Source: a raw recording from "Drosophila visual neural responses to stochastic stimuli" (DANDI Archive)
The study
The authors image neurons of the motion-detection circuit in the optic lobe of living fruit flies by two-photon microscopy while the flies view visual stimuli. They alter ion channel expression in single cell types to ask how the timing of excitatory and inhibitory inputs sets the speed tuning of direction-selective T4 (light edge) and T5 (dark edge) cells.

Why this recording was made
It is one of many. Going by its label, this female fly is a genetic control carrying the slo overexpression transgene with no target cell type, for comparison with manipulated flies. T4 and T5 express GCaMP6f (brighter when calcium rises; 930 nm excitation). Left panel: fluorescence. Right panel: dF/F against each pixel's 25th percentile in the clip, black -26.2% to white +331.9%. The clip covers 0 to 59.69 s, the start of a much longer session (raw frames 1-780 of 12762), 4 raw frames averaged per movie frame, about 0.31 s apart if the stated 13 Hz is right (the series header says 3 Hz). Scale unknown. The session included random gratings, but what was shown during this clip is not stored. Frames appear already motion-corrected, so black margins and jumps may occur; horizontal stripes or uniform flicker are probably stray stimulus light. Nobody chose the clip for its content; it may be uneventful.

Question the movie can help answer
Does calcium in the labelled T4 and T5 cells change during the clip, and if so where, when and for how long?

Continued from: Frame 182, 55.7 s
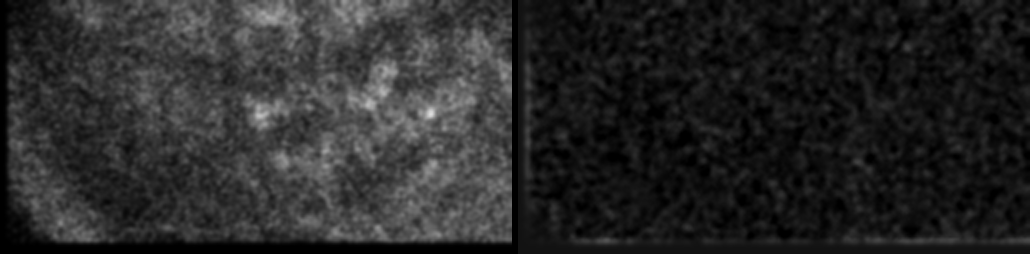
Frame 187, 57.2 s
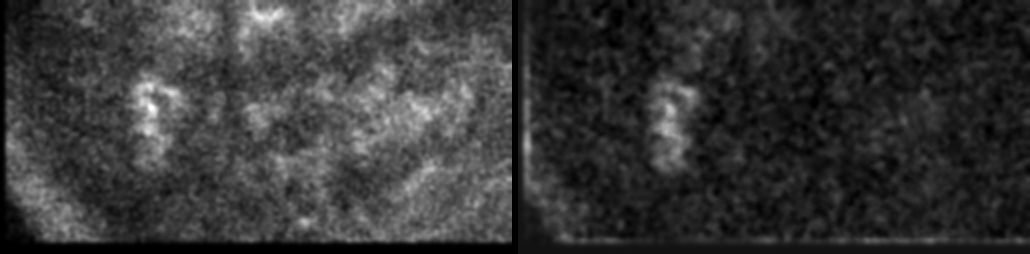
T4/T5 calcium rises again after about 8 s with little activity, but this time it builds in place over about a second instead of jumping and travelling. All is quiet at 56.0 s. At 56.3 s a faint dF/F signal appears in the lower part of the hook and stem, the same processes that were active around 11 and 28–36 s. The stem strengthens at 56.6 s, its hooked upper end becomes clear by 56.9 s, and both are brightest at 57.2 s, with matching raw GCaMP6f. GCaMP6f can rise faster than this, so calcium entry has probably continued or increased, perhaps from prolonged drive or more cells joining.

A clump across the neuropil rises weakly at 56.6–56.9 s and mostly fades by 57.2 s, so its drive was probably weaker and briefer. The edge band rises with the hook and by more than the general background, so its processes probably respond too.

The even stray light climbs between 56.3 and 56.9 s. The hook has now become active with each of three such rises, near 7.7, 32 and 56.5 s, about 24 s apart. Repeated visual drive by a brightening display is therefore the best explanation.

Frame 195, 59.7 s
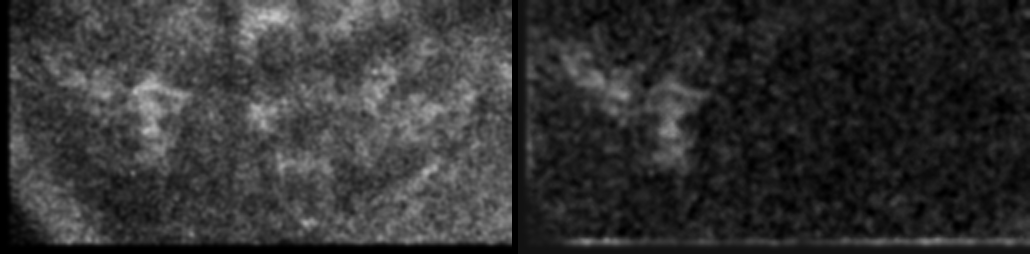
T4/T5 calcium stays raised in the hook and stem for the rest of the clip, then a neighbouring group joins abruptly. The signal peaks near 57.5 s, sags to its weakest at 58.8 s and partly recovers by 59.1–59.4 s, while the hot spots shift between lower stem and hook. Single waves left the hook within about 2 s, so more than 3 s of signal probably needs continued or repeated calcium entry, as in the weak 3 s bout before the first wave, perhaps from prolonged drive or overlapping cells active in turn.

Between 59.4 and 59.7 s, an oblique row of processes on the hook's outer side rises in both GCaMP6f and dF/F as the hook dims slightly. This is the same row that opened the inward wave at 11.1 s, and it again lights up a little over 3 s after the stray light rose and the hook became active. It is therefore more likely the start of another inward wave than of an outward one, although the clip ends before any further step. Elsewhere only faint rises appear, in clumps across the neuropil around 57.8–58.2 s, so activity remains local. The repeated sequence favours visual drive.

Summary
T4 and T5 cells compare excitation and inhibition arriving with different delays from neighbouring points in space. Their preferred motion depolarizes them and opens calcium channels, and GCaMP6f reports the calcium. Here, labelled processes alternate between near-baseline rest and local calcium bouts. One hook-and-stem group is weakly active from 7.7 s, joins an inward wave at 11.1–12.9 s, is active again from about 28.5 s, saturates during an outward wave at 33.8–36.3 s, and stays active from 56.3 s to the end. A second inward wave (23.1–25.2 s) and a second outward wave (45.8–47.4 s) run through mostly other processes, so there are four waves in all. Small bouts occur across the neuropil at about 20.6, 32.9 and 40.6–43.1 s. At 59.7 s the row that opened the first wave lights up again. Five other control flies are active near the same times as the waves, so a shared, timed visual stimulus is the likely driver, although its record is missing.

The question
The movie answers this clearly for the main bouts. Calcium changes strongly but locally, mainly in the dim neuropil facing the edge band and the adjoining mid-neuropil; weaker or briefer rises occur across the neuropil and in the edge band. The frames at 11.1–12.3, 23.4–24.3, 33.8–35.1 and 45.8–47.1 s show it best. Most waves last about 2 s; the 34 s wave takes nearly 4 s including its tail, while single groups often peak for under 1 s. The hook and stem hold weaker signals for about 3 s before the first wave and over 3 s at the end, where the clip cuts them off. The 20.6 and 40.9 s signals are small but above noise; the 26.8 s one is uncertain. Cell type and layer remain unknown, as does any transgene effect without manipulated flies. A uniform background that rises near 7.7, 32 and 56.5 s and falls around 21–27 and 46–51 s is probably display light, not calcium.

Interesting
Waves run inward at 11 and 24 s, but outward at 34 and 46 s, and activity in the other control flies also reverses between the early and late waves. The first wave of each pair follows a rise in display light, the second comes as it falls. T4 responds to brightness increases and T5 to decreases (PMC5582866), so bright edges may drive T4 at 11 and 34 s and dark edges T5 at 24 and 46 s. The order is fairly certain, this assignment is a guess. The stimulus log and direction and polarity tuning of each pixel would test it.

The hook and stem respond in both an inward and an outward wave, so they probably contain cells with different preferred directions, as a dendritic layer would. Their outline is missing from the 24 and 46 s waves, which would fit a bright-edge preference, but the bout from 28.5 s begins before the light rises and is unexplained. Confidence is moderate. Sparse labelling with varied stimuli would test it.

Thin processes light up beside strong cores at 11.1, 34.5 and 46.5 s. Calcium may rise along neurites because voltage spreads through the cell, though passing neurites of other cells could look alike. Confidence is low to moderate. Single-cell labelling with volumetric calcium or voltage imaging would show whether they connect.

